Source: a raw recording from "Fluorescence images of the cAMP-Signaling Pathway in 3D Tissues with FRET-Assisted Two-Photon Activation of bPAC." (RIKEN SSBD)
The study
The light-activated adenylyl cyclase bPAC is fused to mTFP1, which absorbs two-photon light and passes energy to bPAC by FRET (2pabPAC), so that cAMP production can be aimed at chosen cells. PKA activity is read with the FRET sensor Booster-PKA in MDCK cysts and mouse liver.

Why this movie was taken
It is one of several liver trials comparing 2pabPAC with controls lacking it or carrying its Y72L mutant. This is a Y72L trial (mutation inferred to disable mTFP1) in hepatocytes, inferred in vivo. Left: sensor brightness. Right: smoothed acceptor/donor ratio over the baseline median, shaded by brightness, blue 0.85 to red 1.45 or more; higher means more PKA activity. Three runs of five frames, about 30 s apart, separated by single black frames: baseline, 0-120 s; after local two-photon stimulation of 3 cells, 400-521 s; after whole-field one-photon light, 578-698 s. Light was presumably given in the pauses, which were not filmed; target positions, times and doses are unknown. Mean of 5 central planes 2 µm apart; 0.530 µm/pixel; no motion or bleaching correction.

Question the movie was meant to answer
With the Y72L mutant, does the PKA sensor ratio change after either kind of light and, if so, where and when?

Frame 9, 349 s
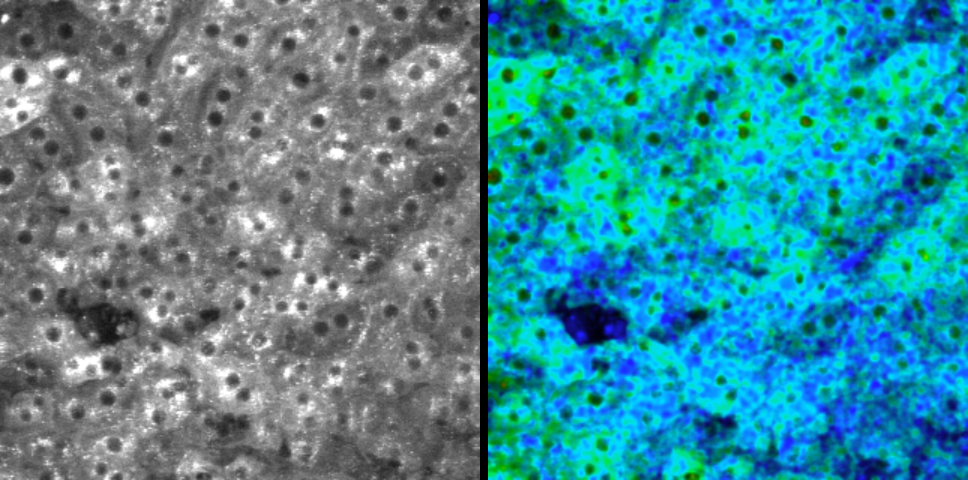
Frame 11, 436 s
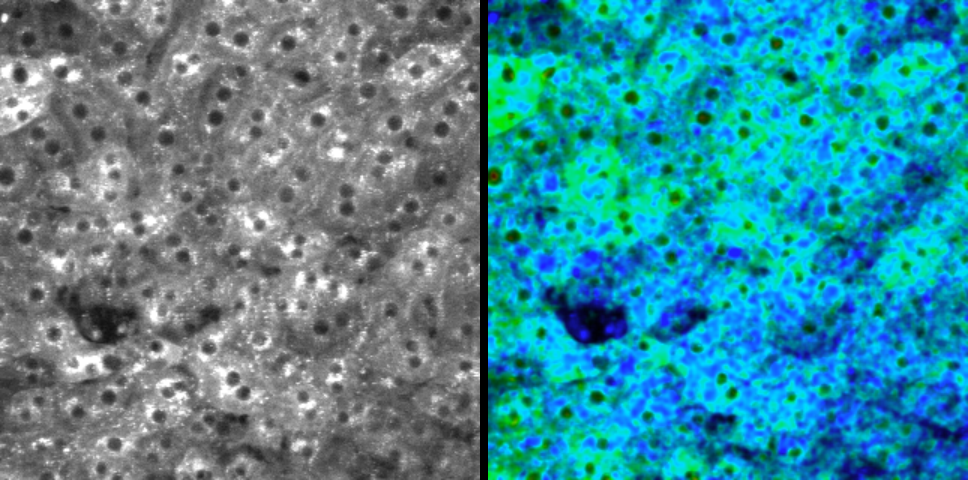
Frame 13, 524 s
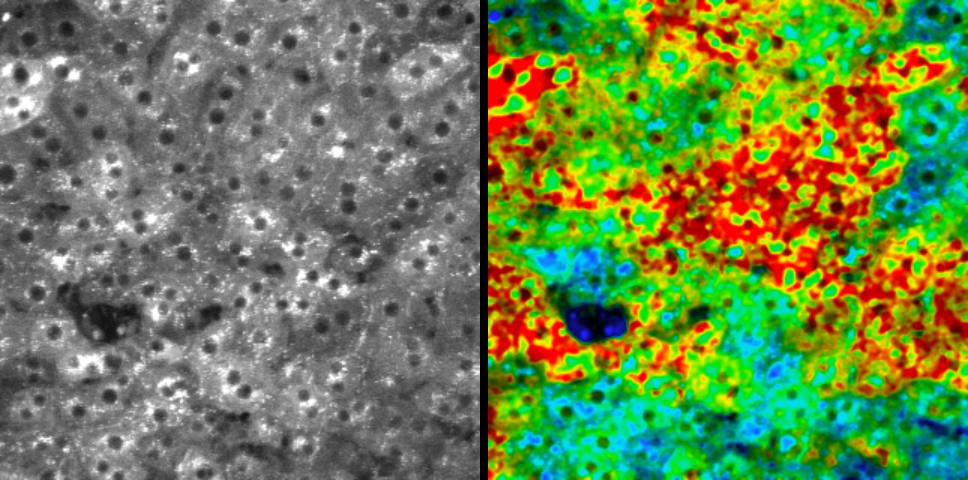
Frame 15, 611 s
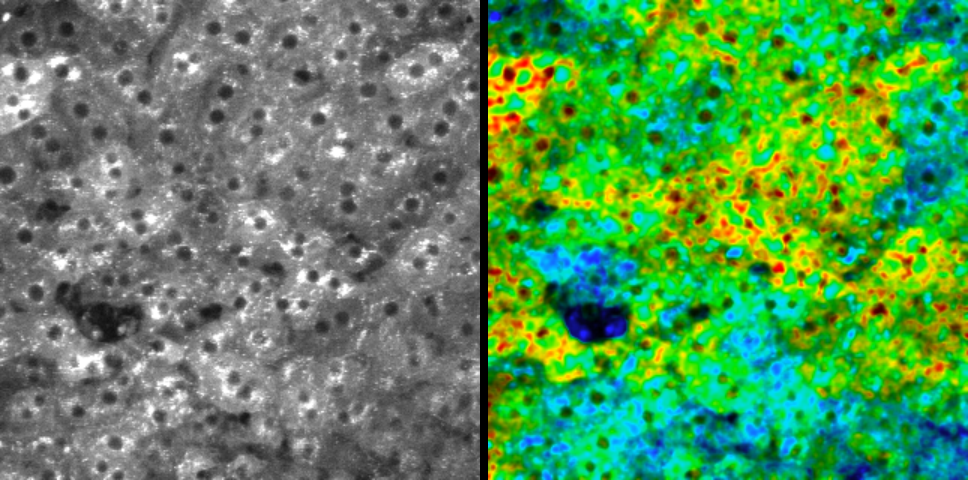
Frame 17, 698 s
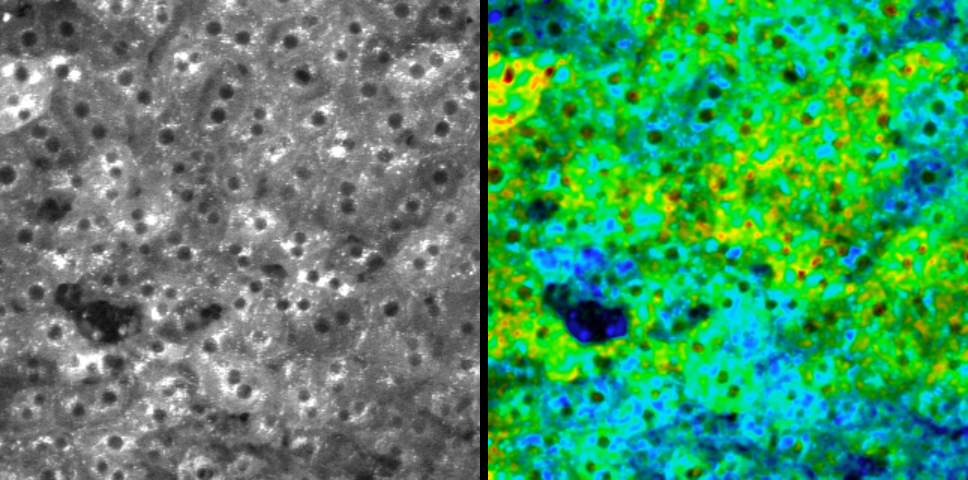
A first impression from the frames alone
Hepatocytes switch off PKA on one shared time course despite very different peak responses. Seen in frames: cells that start near the top of the scale and cells that start at moderate ratios fade together and in place. The notes measured similar fractional loss, with a half-time of roughly 110 s. Inference: if phosphodiesterase or phosphatase activity caused the patchy amplitude, strong cells would be expected to recover more slowly than moderate ones. A shared decay instead suggests that the amplitude is set mainly on the production side, by bPAC amount or light dose, while clearance is similar between cells. Gap-junction equalisation of cAMP could also synchronise decay, but it would be expected to blur the amplitude borders, which stay fairly sharp. Colour-scale saturation in the first frame limits this reading for the strongest cells.

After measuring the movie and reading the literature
Liver-cell PKA signals fade at similar, unequal rates
After whole-field light, liver-tissue regions with about fourfold different PKA responses lose the signal with a typical half-time near 105 seconds, but the rates are not identical: stronger regions tend to be slower in most fields, and the cause of the different peaks was not measured.

After whole-field light, hepatocytes carrying the Y72L construct raise the PKA sensor ratio in patches and then relax. The first reader proposed one time course for strong and moderate cells, with amplitude set by production.

What limits this comes first. cAMP, bPAC level, light dose and phosphodiesterase were not measured, and the pulse was not filmed. The cause of the patchy amplitude is therefore untested.

The decay is similar but not shared. In 138 blocks the median half-time is 105 s, and fractional loss differs little over a fourfold amplitude range (0.52 of frame 14 left in the weakest fifth, 0.58 in the strongest). Yet among 316 nucleus-seeded territories only 204 have rates within 20% of the median, against 285 expected from frame noise. Stronger blocks are somewhat slower, 99 vs 108 s, and this survives changes of region size and restriction to homogeneous territories. Allowing for spatial dependence, the evidence for the trend is modest (p=0.042).

The relation does not generalise. Of four other bPAC movies, one shows no dependence on amplitude and three show slower strong regions, one of them too mobile to trust. A small lasting rise in the control without the cyclase could hide faster decay in weak cells, but cells in one Y72L movie return to baseline, so that correction cannot be applied everywhere.

A saturating sensor is a reasonable reading: in the strongest field, strong regions hold for about 30 s before falling, and a saturating shared-clearance model beats one exponential in two of four fields. It gives no advantage in the main movie without an offset, and a free common time shape fits better than saturation in all four at zero offset. A slow common onset is thus an alternative.

Clearance differences are an unlikely main source of the fourfold amplitude range if light was brief: in a minimal model they change early amplitude by 0.53-1.18x while spreading later fractions from 0.05 to 0.90. That leaves cAMP production, but also PKA or sensor responsiveness; the fall may equally reflect phosphatase action.

Gap-junction equalisation is not evident here: regional contrast does not fall, although one other field shows slight edge softening. Averaging over five planes and display smoothing can make neighbours look alike and could contribute.

Recovery after bPAC pulses, and its dependence on phosphodiesterase, is known in cultured cells (PMC13360413). The source paper was not found. What is left is a modest measurement of rate against amplitude in liver tissue. The decisive test is raw ratios in segmented cells with graded light in the same cells, a phosphodiesterase inhibitor and a bPAC stain.

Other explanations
1. Clearance (phosphodiesterase) differences are the main source of amplitude: about 8%. Direction fits; size does not under a brief pulse. Long illumination was not modelled and would weaken this exclusion. A smaller clearance contribution to the excess rate spread is open.
2. PKA or sensor responsiveness, rather than cAMP production, sets amplitude: about 15%. It predicts the same shared decay; nothing here separates it.
3. Gap-junction exchange synchronises decay: 10-15%. For: after local stimulation in the 2pabPAC movie, targeted sites fall 0.179 to 0.066 while tissue 25-138 µm away rises 0.007-0.013. Against: 0-13 µm rings fall, the 13-25 µm ring is flat, and the far rise may be drift. In main, spatial CV of dR rises 0.47 to 0.53 and edge gradient over median is 0.070-0.076, with no loss; in Y72L 3rd it falls 0.117 to 0.095.
4. Phosphatase or sensor reset, not cAMP removal, limits the fall: 30% as the rate-limiting step; can coexist with the above.
5. Averaging: about 20% as partial cause of the similarity. The movie is a mean of 5 planes with spatial smoothing, and can make neighbours look alike; neighbour rate correlation is 0.24 in main. In the more homogeneous half of main territories, the trend remains (95 vs 117 s, 158 territories). Mixing along z cannot be tested.
6. Clipping or bleaching makes the decay: under 5%.

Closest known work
PMC13360413 (nearest; opened, passages): bPAC(F198Y) pulses with a red Epac cAMP sensor; recovery in about 400 s, slowed or abolished by IBMX. Same: light pulse and spontaneous recovery. Differs: cultured cells, cAMP sensor; the passages read give no rate-against-amplitude result. Left as new: only the per-region rate-against-amplitude measurement with a PKA sensor in liver tissue.
PMC8522238 (opened, passages): bPAC and PACmn with Booster-PKA in neurons; channel-current half-decay 6.4-10 s. Same sensor and enzyme family; different cells, and no rate-against-amplitude result in the passages read.
PMC5571193 (abstract only): bPAC in beta cells, cAMP rise within 5 min and drop at 12 min.
PMC9858506 (abstract only): heterogeneity of cAMP signalling in whole heart; no bPAC, not liver.

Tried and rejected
Strictly shared rate: rejected beyond frame noise, with the caution that frame-to-frame noise omits slow focus or motion drift. Clipping as cause: rejected (frames 14-17 give the same median). Block size: 30, 40, 60 px and nucleus-seeded territories agree in main. Common control offset for all movies: not justified, since Y72L 3rd has regions back at baseline. Neighbour-amplitude regression: no consistent sign (0.02, -0.08, -0.29, -0.20, 0.03) and confounded with saturation. Y72L 2nd_1st moves too much for firm use (frame noise 0.027). Power simulation: +/-10% amplitude-linked rates would give rho -0.66 in main, but assumes frame noise is the only scatter, which a check shows it is not.

